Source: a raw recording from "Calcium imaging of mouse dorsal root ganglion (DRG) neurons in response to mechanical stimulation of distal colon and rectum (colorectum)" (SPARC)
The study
The authors keep dorsal root ganglia (T12 to S1) connected to the colorectum ex vivo, stimulate the gut mechanically (distension, mucosal shear) and chemically, and image the ganglion neurons to characterize colorectal afferents and map where they lie.

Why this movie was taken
One of many recordings of ganglia, stimuli and mice, not chosen for what it shows. It is the L6 ganglion of a female mouse, 21.7 weeks, zymosan group. The file name indicates mucosal shear (fluid flow along the colorectal lining); "Lyr3" is not explained. VGLUT2 sensory neurons express GCaMP6f (brighter when calcium rises); widefield. Only a small share of a ganglion's neurons serve the colon. Top: fluorescence, reduced in size. Bottom: same field, aligned, each spot's rise over its baseline relative to its surroundings (black none, white 4%), lightly smoothed; it hides field-wide changes, and focus shifts, movement or debris can light it up. Rings or crescents there when the tissue shifts are probably dust. 175 frames, 0 to 34.8 s, one kept in 12, so brief events can be missed. Stimulus onset and scale are not recorded; the record's frame rate does not fit this file.

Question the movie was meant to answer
Do any neurons in this ganglion change calcium during mucosal shear, and if so which, when and how?

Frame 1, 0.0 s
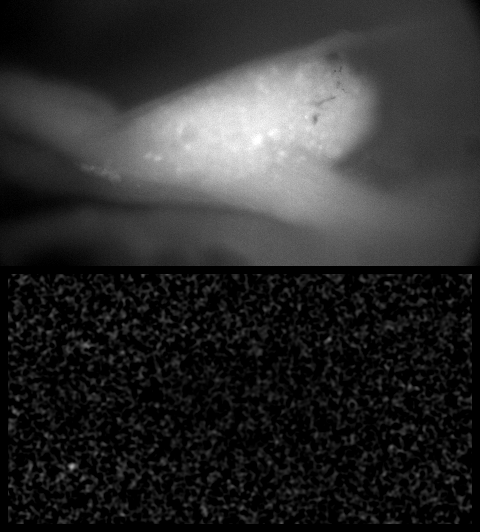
This is a lumbar dorsal root ganglion, L6, whose neurons each send one axon branch out to the periphery and another into the spinal cord. A few of them innervate the colorectum. When fluid shears the lining, mechanically sensitive endings there should depolarize and fire. If those spikes invade the soma, voltage-gated calcium channels open and GCaMP6f in the VGLUT2 neurons brightens within a fraction of a second, then fades over roughly a second or more as calcium is cleared. The experiment asks which somata, if any, do this. The zymosan group probably also bears on whether colorectal inflammation or irritation sensitizes these afferents.

At this moment the ganglion appears quiet. The swollen body packed with somata glows diffusely, because widefield light from deeper cells and fibres adds together, and it narrows into nerve or root bundles. Several somata stand out along one flank, with a short row near the narrow end. This steady brightness could reflect more indicator, higher resting calcium or a shallower position, so it does not show firing. The relative-change map holds only fine noise across the ganglion; its brightest speck lies off the cell-rich body and is not convincing as a neuron. Whether shear has begun is unknown.

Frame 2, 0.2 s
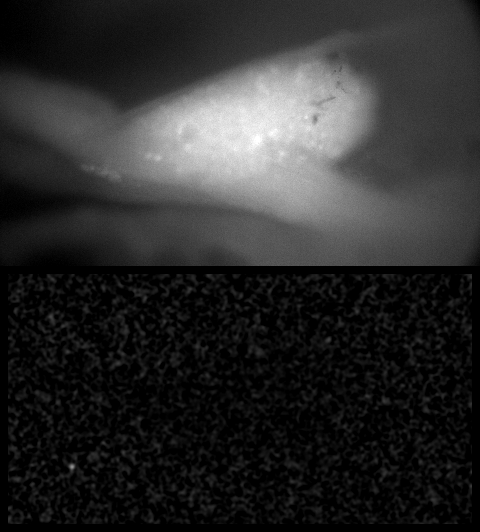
The ganglion stays at rest over this fifth of a second: no soma, neither those along the flank nor the row near the narrow end, brightens in a way that would report calcium entry. GCaMP6f can rise noticeably within this interval after a burst of spikes, so none of the visible neurons seems to have begun a strong burst. Weak or single-spike firing, or activity in deeper cells blurred by widefield light, could still go undetected.

The brightest speck in the relative-change map is still in the same place, slightly dimmer, so it is not single-frame noise as the first note might suggest. It still lies in the dim tissue beside the nerve or root, away from the packed somata, where low baseline light exaggerates small changes. Debris or a fixed defect is therefore more likely than a neuron. This quiet fits either a period before shear or afferents that serve other organs.

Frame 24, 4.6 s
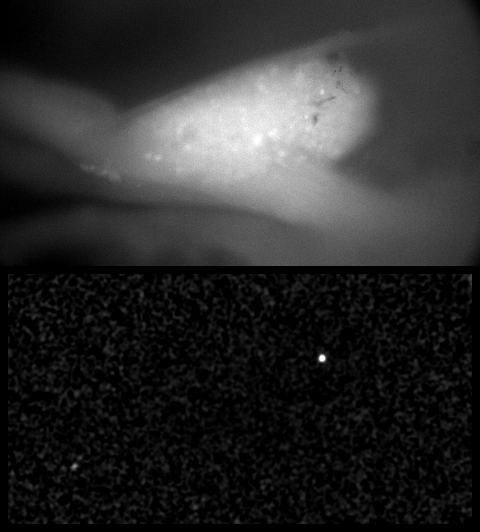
One neuron near the broad end of the ganglion has probably just fired. A compact, soma-sized spot beside the dark strands starts to rise at about 4.2 s, passes the top of the 4% scale within two tenths of a second, and by 4.6 s its centre is about 15% above rest in the fluorescence itself. A rise this fast fits spikes invading the soma and opening voltage-gated calcium channels, with GCaMP6f reporting the influx. Out-of-focus light from neighbouring tissue dilutes the signal, so the cell's true change is probably larger.

The ganglion was not fully silent before this. A second small site, also among the strands but farther out, rises at 1.6 to 1.8 s and again at 4.0 s, to about half the scale and for under half a second each time. The same place also lights up in other recordings of this ganglion, so it is more likely a neuron firing briefly than a flaw at a strand edge.

The tissue holds still, which argues against a focus shift or movement. A drifting particle remains possible for the brighter spot until it fades in place. Such sparse activation fits the few colonic afferents expected here, but without a recorded shear onset it could be spontaneous. The faint speck beside the nerve creeps along slightly, more like debris.

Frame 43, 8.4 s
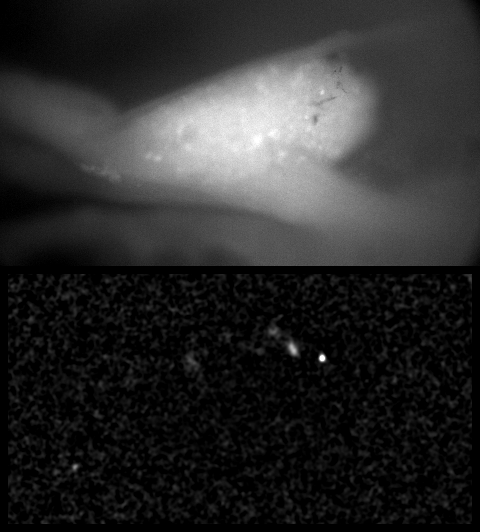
More of the ganglion is now becoming active: after about two seconds with essentially only the first neuron lit, several other sites gain calcium one after another. From about 6.6 s a weak, diffuse patch appears partway toward the narrow end; it is strongest near 7.4 to 7.8 s and is fading, but not gone, by 8.4 s. Its breadth suggests a deeper soma, or several, blurred by overlying tissue. A small site on the far side of the dark strands rises and falls within half a second around 7.0 s, as a very brief discharge would. By 7.8 s two more sites appear near the first neuron, and the closer one is still strengthening at 8.4 s. Each stays in place and starts at its own time, which favours separate neurons over a focus shift.

The first neuron is off the top of the scale, so its apparent plateau hides its true course. In the fluorescence itself its centre climbs to nearly a quarter above rest by 6 to 7 s, then eases to about 17% by 8.4 s. Firing that starts strongly and then slows would do this, and a settled particle would be expected to stay constant. The staggered recruitment could reflect shear reaching afferents with different thresholds or receptive fields, though spontaneous firing remains possible.

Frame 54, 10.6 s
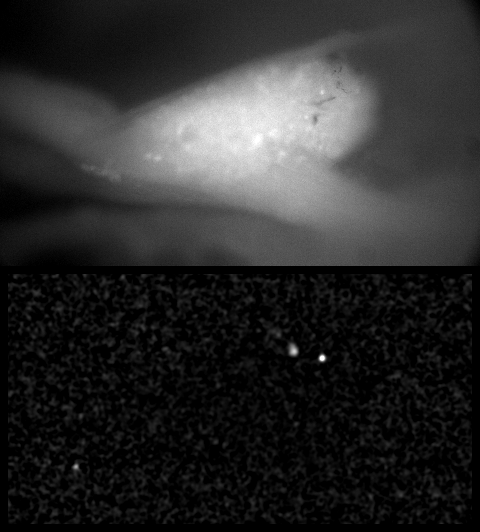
The ganglion's brief recruitment is now giving way to recovery, with no new neuron joining. The weak patch toward the narrow end returns to background by about 9.2 s, finishing the decline already under way. The fainter of the two later sites also fades, though unevenly, and leaves only a trace. Its brighter neighbour keeps gaining calcium until about 9.2 s, stays high for roughly a second, then weakens by 10.6 s. That longer course suggests firing continued there after the others had slowed or stopped, so that calcium extrusion and buffering only lately outpaced entry. These different endings, without tissue movement, support separate neurons. Its outline also becomes rounder as the end farther from the first neuron fades sooner, perhaps because two overlapping cells decay at different rates.

The first neuron still exceeds the 4% scale, but beneath that ceiling its calcium is falling: its centre is now only about 13% above rest, roughly half its peak. A slow, steady decline over about four seconds is far longer than one GCaMP6f transient takes to clear, so the neuron is probably still firing at a decreasing rate. Its sharp, compact form among broader, blurred responses fits a superficial soma. Declining activity could mean adapting afferents or shear ending; the record cannot distinguish them.

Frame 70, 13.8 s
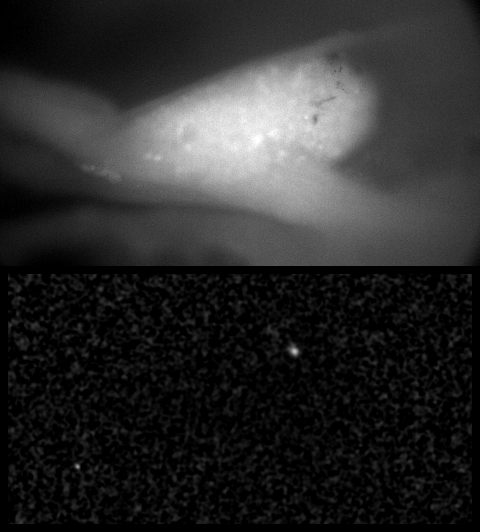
The first neuron has now stopped firing, or nearly so, and is clearing its calcium. It drops below the top of the scale from about 11.8 s, is a trace at 12.8 s and is gone by about 13.4 s, but this is the end of a decline that began near 7 s, when its fluorescence was at its peak. Its centre still holds about 12% above rest at 11 s, then falls to nothing in roughly two seconds, without drift. That final drop is close to the one to two seconds in which GCaMP6f returns to baseline in these somata after spikes (PMC6513768), so the last spikes probably came near 11 to 12 s. A settled particle is now much less likely. The cell was active for about eight seconds, firing less and less.

The neighbouring neuron does not simply recover. Its calcium dips near 11.2 s, rises again to a second peak at about 11.8 s, falls to a low near 13.0 s, then climbs to a third peak at about 13.6 s in a tighter spot. Renewed firing about every two seconds probably outpaces clearance there, either in the same neuron or in one of two overlapping cells. Such independent timing argues against a shared optical shift. Whether the repeats follow changing shear or intrinsic bursting is unknown.

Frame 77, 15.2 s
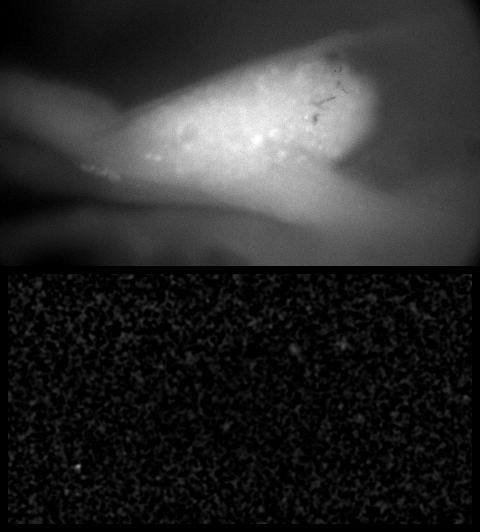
The neighbouring neuron's latest burst has ended, so the ganglion is close to rest again. Its calcium falls in place from its peak at 13.6 s and is nearly at background by 14.8 s, a smooth decline of about a second that fits GCaMP6f once spiking stops and calcium is pumped out or buffered. The restart was therefore short, and the cell's later activity looks like separate bursts rather than one sustained discharge. A trace returns there at 15.2 s, still near the noise but at exactly the same place, as a further burst would begin.

Meanwhile a weak site farther toward the broad end, beside the dark strands, emerges from about 14.2 s and is clearest at 15.0 to 15.2 s. It could be low-rate firing in a deeper neuron. The ganglion as a whole does not move at this time, so a tissue shift is a poor explanation, but a local shift of the high-contrast strands is not excluded, and the site needs to strengthen or recur in place. The speck beside the nerve persists throughout, unlike a firing soma.

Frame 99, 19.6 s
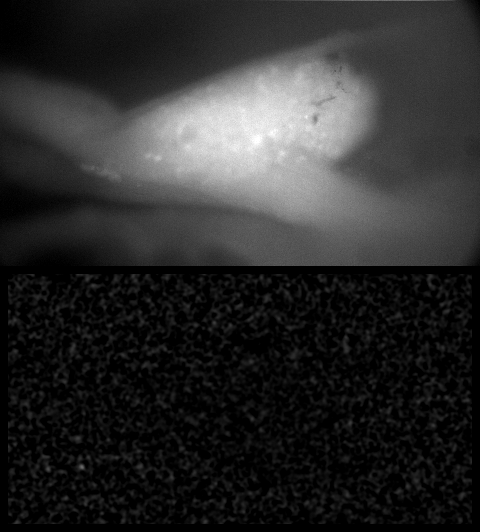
The neuron that restarted earlier keeps discharging briefly, and the first neuron fires again. The neighbour's faint trace at 15.2 s grows to a peak at about 15.8 s and clears by 16.4 s; it returns at the same place at 18.0 s, peaks near 18.4 s and fades over the next second. Together with its earlier peaks this gives a rise about every two to two and a half seconds, each weaker than the early ones. In these ganglia a single spike can give a visible transient that is gone within one to two seconds (PMC6513768), so each late rise may be only one or a few spikes.

The compact site just beside the dark strands that gains calcium from 15.8 s, peaks at about 16.4 s and is gone by about 17.4 s is in exactly the position of the first neuron, silent since about 13.4 s. Its new response is far weaker than its first and lasts under two seconds. A particle would not vanish and return to the same spot, so this is good evidence that it is a neuron. It peaks after its neighbour has already begun to recover, so the two cells keep separate timing. The weak site farther toward the broad end has faded.

By 19.6 s the ganglion is near rest. Repeated discharges could reflect pulsatile flow, gut contraction or intrinsic excitability. The speck beside the nerve slides slightly relative to the ganglion, supporting debris.

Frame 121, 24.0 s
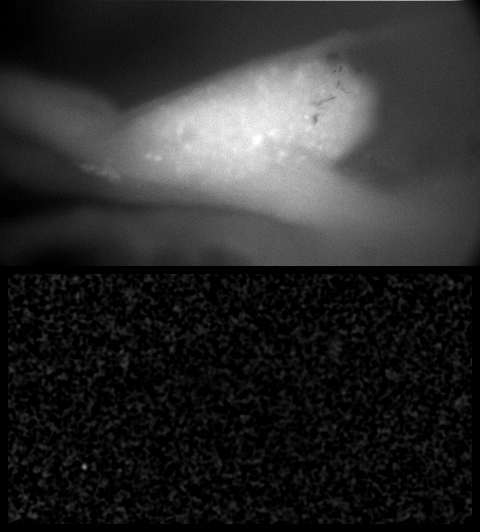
The ganglion has settled close to rest, with only weak, brief activity left. From 19.6 to 24.0 s no soma shows a strong calcium rise, and the region partway toward the narrow end stays at background. The first neuron's position shows a short, faint rise at about 20.6 s, well below its rise near 16.4 s, and its bursting neighbour shows at most a trace at 21.2 s. If real, these are a spike or two in cells whose bouts are running down, but they are too close to the noise to be sure.

The diffuse site among the dark strands that appeared around 15 s returns between about 19.6 and 21.4 s, is clearest at 21.2 to 21.4 s, and then fades. Recurrence in one place while the ganglion holds still makes a weakly firing, perhaps deeper, neuron somewhat more likely than tissue motion, though it remains marginal.

The drive may have weakened, or the endings may have adapted to continuing shear. Spontaneous firing that has lapsed would look the same. The speck beside the nerve persists through this quiet, again unlike a firing neuron. Because the true frame rate is uncertain, the order of events is safer than their durations.

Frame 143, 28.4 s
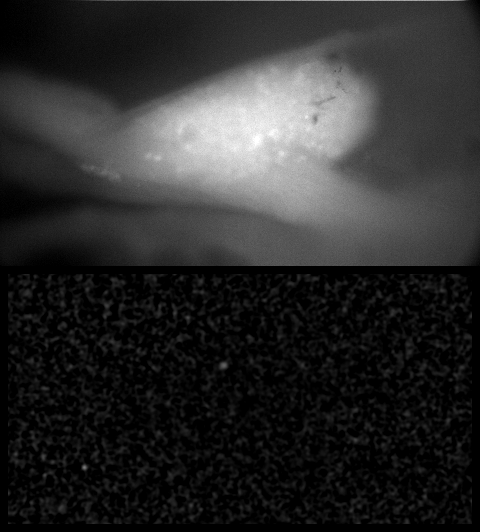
After roughly eight seconds with at most faint flickers, one neuron in the middle of the ganglion probably starts firing, so the rest described in the last note was a pause, not the end of activity. A compact, soma-sized site, away from the cells that burst near the broad end, is at background at 27.0 s, clear at 27.6 s, strongest at about 28.0 s and already weaker, in the same place, at 28.4 s. Calcium entry during a short spike burst, or even a few spikes, would explain this. The rise is modest, about half the 4% scale at most, and hard to see in the raw fluorescence, as expected if light from surrounding tissue dilutes it.

The tissue holds still and the earlier bursting neurons stay silent, which argues against a focus shift. The site lies clearly apart from the weak patch active around 7 s, and it is compact where the patch was broad, so it is probably a new cell joining. A lone late response fits either a higher-threshold afferent or spontaneous firing; fading fully in place would strengthen its identity as a neuron.

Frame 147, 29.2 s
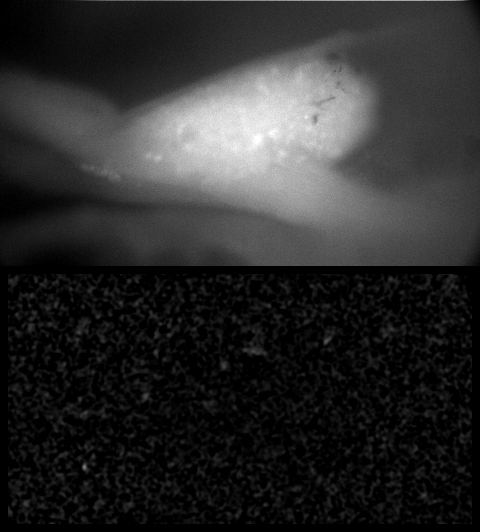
The mid-ganglion neuron is clearing its calcium. Its compact spot has been fading in place since about 28.0 s and is faint by 29.2 s, as expected once spiking slows and extrusion outpaces entry. This fade strengthens its identity as a neuron.

Other sites may be joining as it declines. A weak patch just toward the broad end emerges at 28.8 s, then broadens into a streak by 29.0 to 29.2 s, wider than a single soma. It could be two neighbouring neurons or one deeper, blurred cell. A fainter spot toward the narrow end is clearest at 29.0 s and already weaker at 29.2 s. At 29.2 s a small site also lights up among the dark strands, at the same place that rose briefly at 1.6 and 4.0 s, which suggests the same neuron firing again.

The ganglion itself does not move measurably over this second, and the debris beside the nerve shifts independently of it, so a general tissue shift from flow or gut contraction is a poor explanation for these rises. They are still close to the noise, so recruitment is less certain than before. The earlier bursting neurons remain silent.

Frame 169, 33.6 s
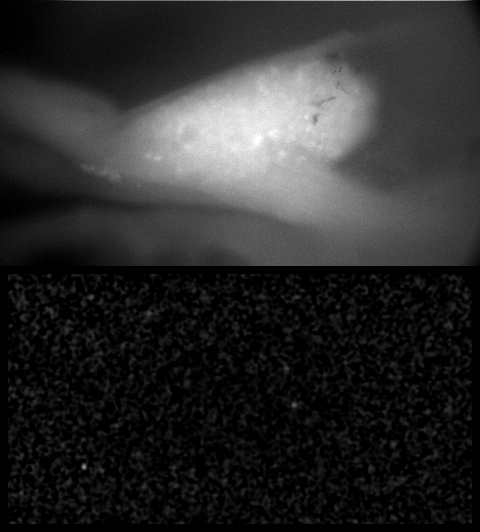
The mid-ganglion neuron finishes recovering: its spot, already fading at 29.2 s, is gone by 30.0 s, as expected once spiking stops and calcium is cleared. Activity has moved to a site beside the dark strands. The mark from 29.2 s becomes a compact spot with three peaks, near 30.0, 30.8 and 31.6 s, with partial dips between, and is gone by 32.2 s. A neuron giving short discharges about 0.8 s apart would do this, with calcium not quite cleared between them. The spot stays in place while the ganglion holds still, and the same place responds much more strongly in other recordings of this ganglion, so a shift of the strand edge is unlikely.

The broad patch toward the broad end from the mid-ganglion cell seems to fire in weaker repeated bouts. It vanishes by 30.0 s, returns faintly at 30.6 to 31.4 s, is absent at 32.2 s, is clearest at 32.6 to 32.8 s and is gone by 33.6 s. Its breadth fits a deeper neuron or a small cluster, and its timing differs from the strand site, so one shared cause is unlikely.

A small spot near the bright flank somata at 33.6 s is too new to call a response. Whether shear drives these late bouts remains unknown.

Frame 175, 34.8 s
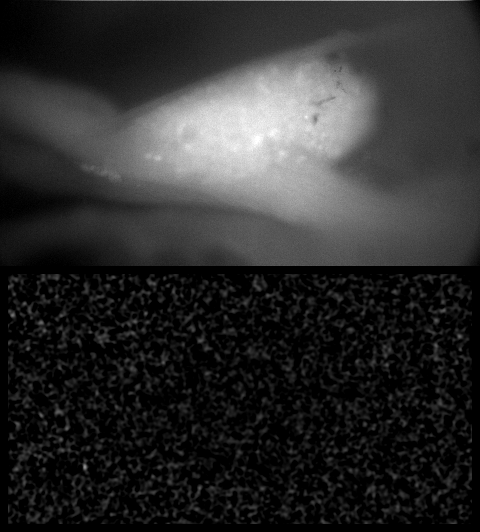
The ganglion ends the recording near rest, with no new sustained firing. The small spot near the bright flank somata dims at 33.8 s and is lost by 34.0 s, after less than a second, so it remains unconfirmed as a neuron's response. Beside the dark strands, the neuron that fired repeatedly from about 29 to 32 s probably gives one more brief discharge: the same site rises at 34.2 s, stretches slightly at 34.4 s and is nearly gone by 34.6 s. A fainter spot nearby, toward the middle of the ganglion, flickers at the same time and is too weak to call. The coarser grain at 34.8 s extends beyond the ganglion, so it is noise rather than widespread calcium entry. The debris speck persists.

Across the movie, a few neurons probably did change calcium: one near the broad end with a large rise that declined over about eight seconds and a small second response near 16.4 s, a neighbour discharging repeatedly at lengthening intervals, a mid-ganglion cell firing once, and a cell among the dark strands firing briefly at the start and in a cluster near the end. Their different timing suggests separate neurons, perhaps with different thresholds or adaptation. Without the shear timing, none can be assigned to the colorectum from this movie alone, nor separated from spontaneous activity.

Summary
L6 dorsal root ganglion neurons carry signals from peripheral endings toward the spinal cord. When spikes invade a soma, calcium enters through voltage-gated channels and GCaMP6f brightens, then fades as calcium is cleared. The ganglion was quiet at first except for brief rises at a site among the dark strands (1.6 and 4.0 s). From 4.2 s a compact neuron near the broad end rose sharply; its centre peaked nearly a quarter above rest at 6 to 7 s, halved by about 10.6 s and recovered by about 13.4 s, then rose weakly again near 16.4 s. A diffuse patch toward the narrow end rose near 7 to 8 s. By 7.8 s two sites joined near the first; the stronger peaked near 9.6, 11.8, 13.6, 15.8 and 18.4 s, generally weakening. After a nearly quiet period from about 19.6 s, a mid-ganglion site rose at 27.4 s and was gone by 30.0 s. The strand site fired again from 29.2 to 32 s and at 34.2 s, with other weak changes, and the ganglion ended near rest. The true frame rate is uncertain, so the order is firmer than the durations.

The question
Partly answered. A few neurons probably changed calcium: the strongly responding cell near the broad end (4.2 to about 13 s, and again at 15.8 to 17 s), its repeatedly active neighbour (7.8 to about 19 s), a fainter adjoining site (around 8.4 s), the diffuse patch (around 7.5 s), a mid-ganglion cell (27.4 to about 29 s) and the strand cell (1.6, 4.0, 29.2 to 32 and 34.2 s). The 8.4 s and 28.4 s frames show the earlier and later activity; 0.0 s and 34.8 s show near-rest. Each rose and faded in place while the ganglion moved by less than a tenth of a pixel, which favours neurons over tissue movement. The broad patch after 29 s, the other weak strand site and the flank spot are uncertain. In four other recordings of this ganglion (two shear, two probably distension), the repeatedly active neighbour and the diffuse patch also rise strongly at about 4 to 6 s, which suggests a repeated stimulus drives them. Without shear onset this cannot be proved here, nor can the movie show that these cells serve the colorectum or that zymosan mattered.

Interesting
1. One cell rose strongly and declined over about eight seconds, while its neighbour peaked every two to two and a half seconds. This could reflect different adaptation, or intrinsic rhythm; in earlier work single spikes gave transients that cleared in one to two seconds (PMC6513768), so the late peaks may be one or a few spikes each. I am fairly sure the patterns differ, unsure why. Repeated, time-stamped shear steps with single-fibre recording would test it.

2. The neighbour and the diffuse patch start within about a second of each other here and in the four other recordings, under both shear and probable distension. Muscular-mucosal afferents respond to both stimuli (PMC6513768), so a shared gut stimulus is the simplest reading. Coupling through satellite glia, which increases with colonic inflammation (PMC4602093), is a less likely alternative. The strong first cell barely responded in the other recordings, shear included, so its link to the stimulus is weaker. Confidence is moderate for the shared timing, low for the class. Recorded stimulus times, retrograde colonic tracing and gap-junction blockers would help.

3. The brightest resting somata along the flank showed no convincing rise; only small spots near them flickered briefly, including the one at 33.6 s. They may serve other organs, or carry high resting calcium that limits further brightening. The lack of response is moderately sure, its cause unknown. High potassium at the end would show whether they can respond, and a ratiometric indicator would measure resting calcium.

